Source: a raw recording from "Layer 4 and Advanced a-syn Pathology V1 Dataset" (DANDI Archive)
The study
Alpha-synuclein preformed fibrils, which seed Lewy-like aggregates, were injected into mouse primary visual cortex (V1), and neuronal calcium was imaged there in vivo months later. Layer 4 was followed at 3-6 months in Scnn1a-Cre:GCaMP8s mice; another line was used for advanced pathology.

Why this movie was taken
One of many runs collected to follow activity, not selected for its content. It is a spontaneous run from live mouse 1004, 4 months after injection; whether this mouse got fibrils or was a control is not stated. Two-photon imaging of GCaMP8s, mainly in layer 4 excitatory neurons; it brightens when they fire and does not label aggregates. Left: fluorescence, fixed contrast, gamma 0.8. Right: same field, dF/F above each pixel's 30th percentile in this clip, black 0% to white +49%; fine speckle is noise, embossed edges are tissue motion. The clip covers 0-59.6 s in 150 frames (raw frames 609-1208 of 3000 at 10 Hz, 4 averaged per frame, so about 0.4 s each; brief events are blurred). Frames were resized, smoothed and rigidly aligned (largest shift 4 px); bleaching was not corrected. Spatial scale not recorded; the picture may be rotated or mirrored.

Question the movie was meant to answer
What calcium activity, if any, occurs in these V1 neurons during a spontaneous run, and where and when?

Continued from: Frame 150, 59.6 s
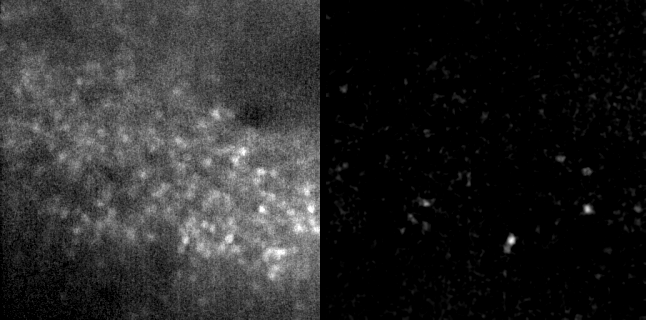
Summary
Layer 4 excitatory neurons combine thalamic and recurrent input. Their spikes admit calcium, which brightens GCaMP8s until pumps and buffers clear it. In this minute, small, changing sets of somata were active. Single cells rose one after another at 0-3.2 s, and the field was quiet at 5.6-7.2 s. A loose group formed at 8.4-12.0 s and faded by about 14 s. Two field-wide rises followed at 15.2 and 16.8 s with little somatic firing beyond a small lower-margin cluster, then near silence at 18.0-18.8 s. From 19.2 s recruitment was more frequent: a deep dense-half neuron and an opposite-half pair stayed active around 23-28 s, and the band was nearly silent at 36.4 s. Three separated cells then fired together at 37.6-39.2 s, and longer plateaus followed at 41-51 s, with a brief synchronous response at the far end at 49.2-49.6 s. The densest co-active set came at 55-57 s and wound down by 59.6 s. Plateaus lasting seconds probably reflect repeated spiking, since the indicator's half-decay is about 0.2 s in mouse brain (PMC10060165). Brief field-wide rises of roughly 10-15%, for example at 15.2, 19.2, 21.6, 23.6, 26.8 and 37.2 s, came without sideways movement and probably include much neuropil activity; clear movement occurred at 2.0, 4-5 and 39.6-40 s.

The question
The movie answers this partly. Layer 4 somata do show calcium activity: sparse, mostly staggered, scattered through the labelled band and often along its lower margin, with quiet spells near 6-7, 13.2-14.4, 18-18.8, 26.0, 36.4 and 52.4-53.6 s, though a few cells often stayed active through them. The best evidence is compact signals that outlast a falling background: the deep dense-half cell at 23.6-26.8 s, the three cells at 37.6-39.2 s and the lower-margin soma that was raised from 46.0 s to the end. Weak cells remain ambiguous, and the field-wide rises cannot be assigned with certainty because small changes of depth are not measured. The movie cannot give spike counts, causal order or what drove the activity. With treatment unstated and aggregates unlabelled, it says nothing about alpha-synuclein effects.

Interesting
1. Adjacent somata are often active together but stop separately (26.8-28.8, 41.6-51.2, 57.6-59.6 s). They may share input while differing in excitability or inhibition. Moderately sure of the pattern, unsure of the cause; signal spreading between touching cells could contribute. Test with neuropil-corrected traces from the full run, pair correlations against distance, and paired recordings.

2. Field-wide rises recur, usually without any lateral shift, and more somata tend to be active while they last. Similar or larger jumps occur in a steadier run from the same mouse, which favours neuropil calcium over motion; V1 neuropil is coherent over at least 200 micrometres in other work (PMC5519560). The presumed vessel broadened clearly only at 19.2 s. Arousal is one possible driver, though locomotion effects on layer 4 cells depend on visual context (PMC5030095). Confident that the rises occur, moderately sure they are not lateral movement, unsure of their source. Test with pupil and running records plus a calcium-insensitive reference fluorophore.

3. Some somata, such as the bright one nearest the presumed vessel, stay bright in raw fluorescence with little dF/F. This may mean high expression, raised resting calcium or tonic firing hidden by the percentile baseline. Low confidence in any one. Test with targeted electrophysiology or lifetime calcium imaging, then compare fibril and control mice.

